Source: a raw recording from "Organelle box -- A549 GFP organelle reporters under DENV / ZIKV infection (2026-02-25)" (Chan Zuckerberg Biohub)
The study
Live A549 human lung adenocarcinoma cells, each well carrying one GFP-tagged organelle marker, were imaged in 3D every 6 h on a spinning-disk confocal in two uninfected wells, one Dengue-infected well and one Zika-infected well.

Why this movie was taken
It is one uninfected control field (well B5) of the GOLGA2 set, which has 16 uninfected, 9 Dengue and 9 Zika fields, a reference for the infected wells. Nobody chose it for what it shows. Left panel: GFP-tagged GOLGA2, a Golgi apparatus marker, as a maximum projection that may not span the whole cell depth, shown with gamma 0.7; the brightest parts can saturate. Right panel: label-free phase of the same field, one plane. Only a minority of cells on this plate appear to carry the tag. Scale 0.352 µm per pixel. Four frames, at 0, 6, 12 and 18 h after the first; cells can move, divide or detach unseen between them. No correction for bleaching, drift or focus was added. Fields of one well may overlap and are not independent replicates.

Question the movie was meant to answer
Without virus, how do the GOLGA2 signal's distribution and brightness and the cells' shape and number compare across the 18 h?

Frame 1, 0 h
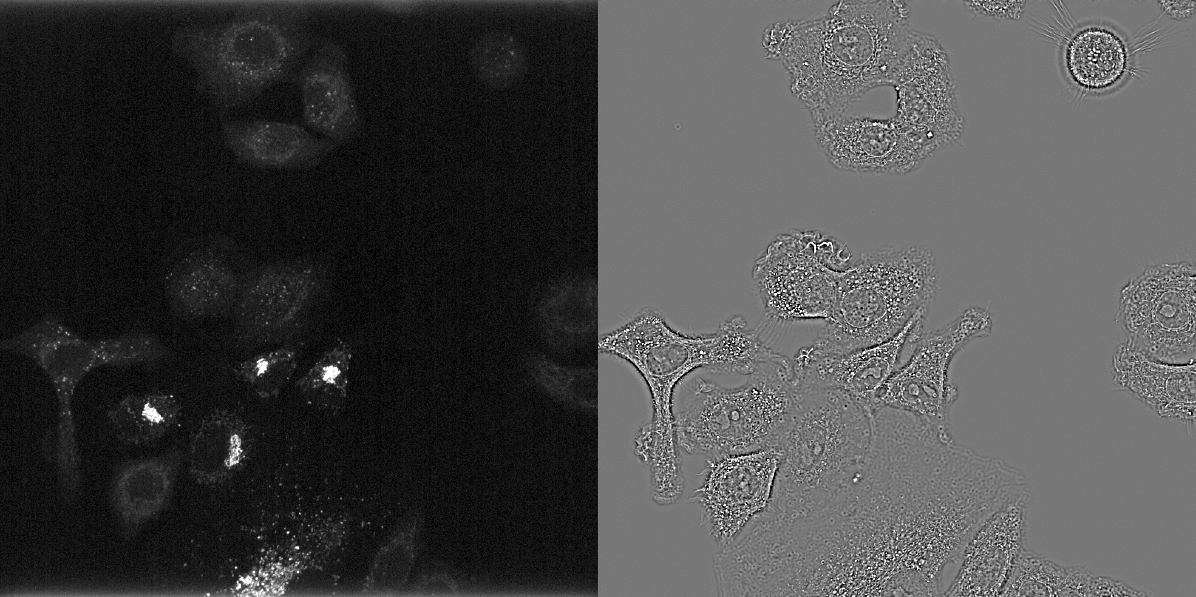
These uninfected A549 cells are in ordinary interphase, and the few that clearly carry the tag hold their Golgi in one piece. GOLGA2 (GM130) is a matrix protein on the cytoplasmic face of the cis-Golgi. In other work it helps tether vesicles arriving from the ER and helps link stacks into a ribbon, which dynein gathers along microtubules near the centrosome. Dengue and Zika assemble at the ER and mature through the Golgi, so this well sets how much Golgi shape, GOLGA2 brightness and cell number vary without virus over 18 h.

Four neighbouring cells show compact GOLGA2 ribbons: three dense clusters and one elongated along one side of its nucleus, as expected of intact, polarized Golgi. Most other cells have only faint cytoplasmic haze and specks around a dark nucleus, probably autofluorescence in untagged cells. A very large, flat cell instead holds many scattered bright puncta; these could be a dispersed Golgi or autofluorescent lysosomes, and its size suggests a polyploid or senescent-like state.

The cells form loose islands with free substrate between them, leaving room to spread and divide. One isolated cell has rounded up on radiating retraction fibres, as in mitosis, though no chromosomes are resolved to confirm it.

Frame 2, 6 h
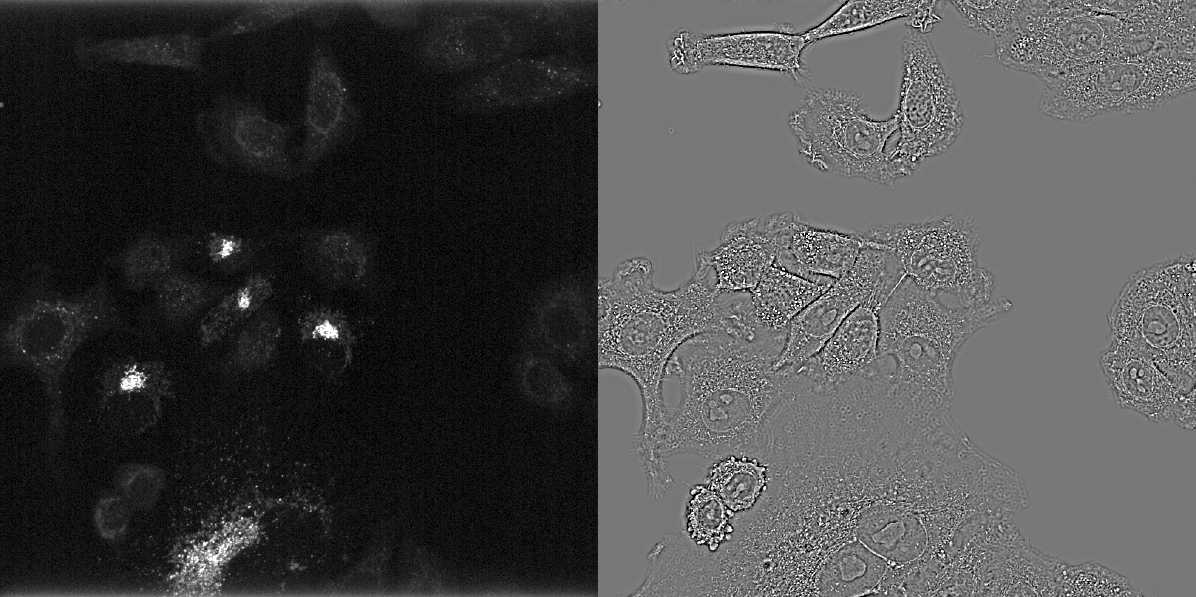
Over these 6 h the cells moved, spread and very probably divided, while the tagged ones kept a single juxtanuclear Golgi. Four cells again show compact GOLGA2 clusters, but unequal ones: two small cells in the crowded part of the island hold roughly half the signal of the other two, as smaller, newly divided cells might, though saturation makes this approximate. Most have shifted too far to match confidently to their earlier selves. Some clusters look more lobed, with a speckled surround, which fits normal ribbon remodelling and ER-Golgi traffic rather than fragmentation.

The rounded cell is gone. Two flat, adjoining cells now lie near its place, probably its daughters, although migration into the field could also explain them. Another touching pair of small, rounded cells, their surfaces covered in blebs, sits where one weakly fluorescent cell had been, consistent with recent division. The central island also holds more small cells.

The giant cell now shows two large nuclei, supporting a binucleate or polyploid state, unless the line between them is a cell border. Its puncta crowd beside the nuclei, where either Golgi elements or lysosomes would gather. They are about six times brighter than similar scattered puncta in a binucleate giant cell of another uninfected well, which favours tagged Golgi elements without excluding lysosomes.

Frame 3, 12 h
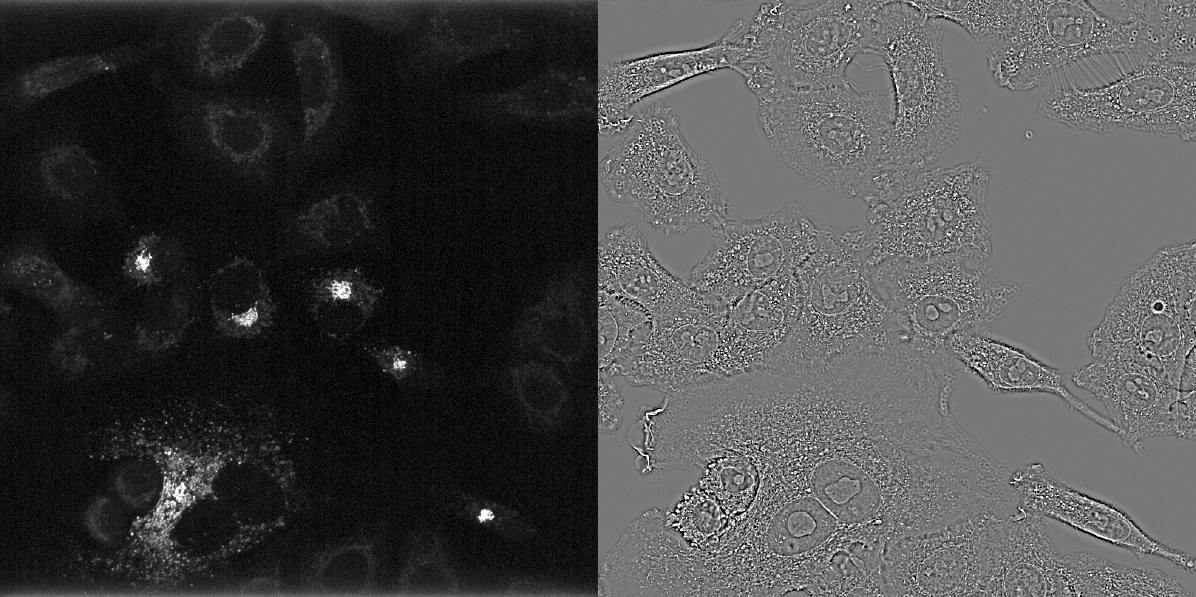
The tagged cells again keep their Golgi gathered as one dense cluster beside the nucleus, even as they move and change shape. Five compact GOLGA2 clusters are now visible instead of four. The extra one need not be new expression: two spindle-shaped, trailing cells now occupy formerly bare substrate, each with its own cluster, and at least one probably migrated in or separated from the island. Elsewhere, two cells that touched have pulled apart, leaving a fan of retraction fibres. Overall the cells have spread from about 60% to 80% of the substrate.

The giant cell's two nuclei now clearly share one cytoplasm, so it is binucleate. Its densest puncta fill the strip beside them, some rounded like lysosomes, so their identity stays open. This cell has moved further into view and contributes about a quarter more signal, while the rest of the field has not brightened, so nothing here shows that GOLGA2 rose.

The small pair is still rounded and blebbing, which is slow for daughters of a recent division but possible if they are confined. The giant cell has advanced around them on two sides and its puncta skirt them, yet their outer side still faces bare substrate. They therefore sit in a notch of its margin and are not enclosed.

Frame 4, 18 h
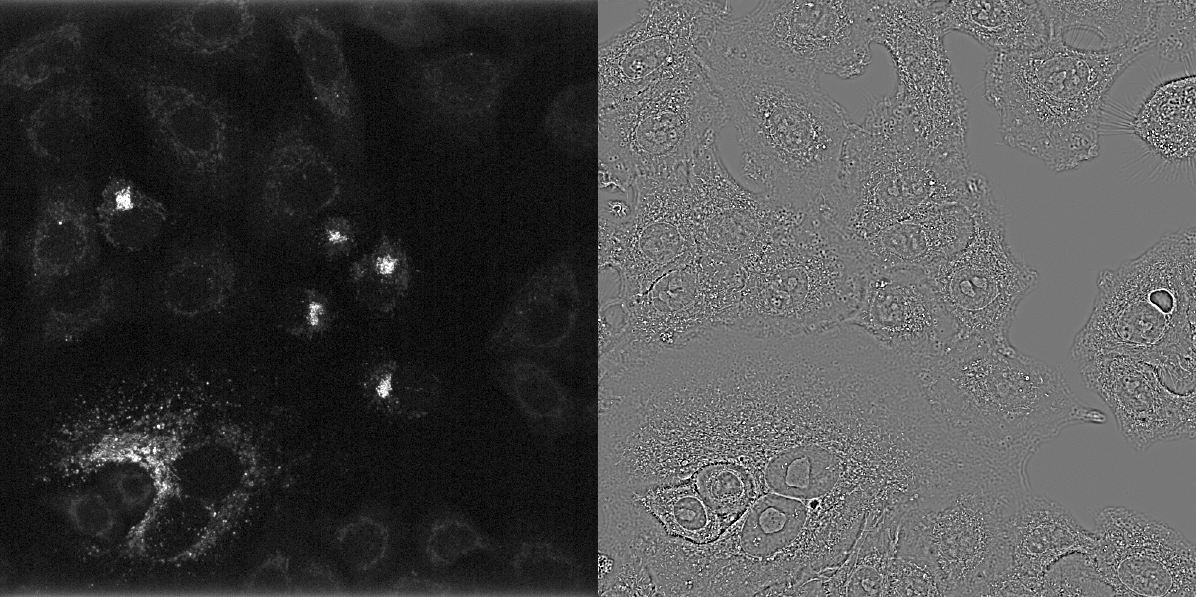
The five tagged cells again each keep one compact, juxtanuclear Golgi, although their positions relative to one another have changed. The two spindle-shaped cells have lost that form. A flatter cell with a short, blunt tail and a GOLGA2 cluster now lies beside the island, so at least one probably spread and rejoined it, though identities cannot be traced across 6 h. Cells now cover about nine-tenths of the substrate. A cell cut by the field edge has contracted into a dome on retraction fibres; it could be entering mitosis, but it is not yet a sphere and a nucleus may still be present, so simple retraction is possible.

The giant cell's puncta have redistributed from a central strip into an arc around the small pair, with little change in their total signal, perhaps as shifting nuclei and neighbours displace its organelles. Thin lamella now fills the notch that had been open beside the pair, so they are ringed by flat cytoplasm. They have stopped blebbing and one has stretched into an angular shape. Both keep distinct borders and intact nuclei, which fits two live cells caught in a closing cleft better than digestion, though engulfment is not excluded.

Across 18 h, this field shows motility, spreading and probable division without Golgi breakdown in the clearly tagged cells. The brightest parts of their clusters have dimmed modestly, as they also do in other uninfected fields; bleaching, focus or dilution could cause this. The giant cell's ambiguous puncta should be assessed separately.

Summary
GOLGA2 marks the cis-Golgi, which in other work microtubules and dynein gather near the centrosome. In these uninfected A549 cells, that organization persisted while the cells moved and changed shape. At 0 h, four clearly tagged cells each held one compact juxtanuclear Golgi, and an isolated, apparently untagged cell had rounded up on retraction fibres, as in mitosis. By 6 h that cell was gone and two flat cells lay near its place, probably its daughters. Tagged Golgi remained gathered, some with speckled surrounds. At 12 h, five tagged cells were visible, two of them spindle-shaped with trailing tails. By 18 h all five clusters were still compact, the spindle forms were gone, cells covered about 90% of the substrate (about half at 0 h), and a cell at the field edge had partly rounded.

A giant flat cell behaved differently. It was clearly binucleate by 12 h, and its scattered puncta moved from a strip beside its nuclei into an arc around two small cells by 18 h.

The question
The movie answers partly. All four frames show one compact juxtanuclear GOLGA2 cluster per clearly tagged cell (four at 0 and 6 h, five at 12 and 18 h), without visible dispersal. No clearly tagged cell was caught in mitosis, when Golgi normally disperses (PMC8834581). The brightest parts of the clusters dim modestly: their mean signal falls by roughly 15%, and saturated area shrinks. Three other uninfected fields show the same direction, so bleaching, focus or dilution must be allowed for before reading such a fall as infection. Saturation and untracked identities prevent an exact value. Total field signal is misleading because the giant cell comes into view, mostly between 0 and 6 h, and background rises at 18 h. Cell shapes range from flat to spindle-shaped and rounded. Visible cells rise from about 20 at 0 h to the upper twenties at 18 h, counting edge cells; division and migration cannot be separated. One field gives no comparison with infection.

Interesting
1. *Cells in a notch of a giant cell.* The small blebbing pair seen at 6 h lies in a notch of the binucleate cell at 12 h, still facing bare substrate. By 18 h lamella fills that gap, blebbing has stopped and one cell has stretched, with nuclei and borders intact. Encirclement in the plane is clear at 18 h only. Confinement or overlap explains it at least as well as entosis, whose inner cell is typically round in a vacuole at first (PMC10907354). Membrane labelling with 3D imaging every few minutes, plus LAMP1 staining, would test it.

2. *Dispersed puncta in the giant cell.* These may be Golgi elements spread by polyploidy or senescence, or autofluorescent lysosomes. They are five to six times brighter than similar puncta in a binucleate giant cell of another uninfected well, which favours tagged Golgi, and GM130 does disperse in senescent fibroblasts (PMC4661525). Lysosomal load could still differ between cells. Antibody staining for GOLGA2 and LAMP1, spectral imaging and senescence-associated β-galactosidase would separate these.

3. *A growing inclusion.* A cell in an island at the field edge contains a small round body about 4 µm wide beside its nucleus at 12 h and a dark, bright-rimmed one about 8 µm wide in a similar position at 18 h. It could be a swelling macropinosome, a vacuole or ingested debris. I am moderately confident it is the same structure, but not of its nature. Similar bodies appear in another uninfected well, so they do not need virus. Dextran uptake, LysoTracker and frequent phase imaging would help.

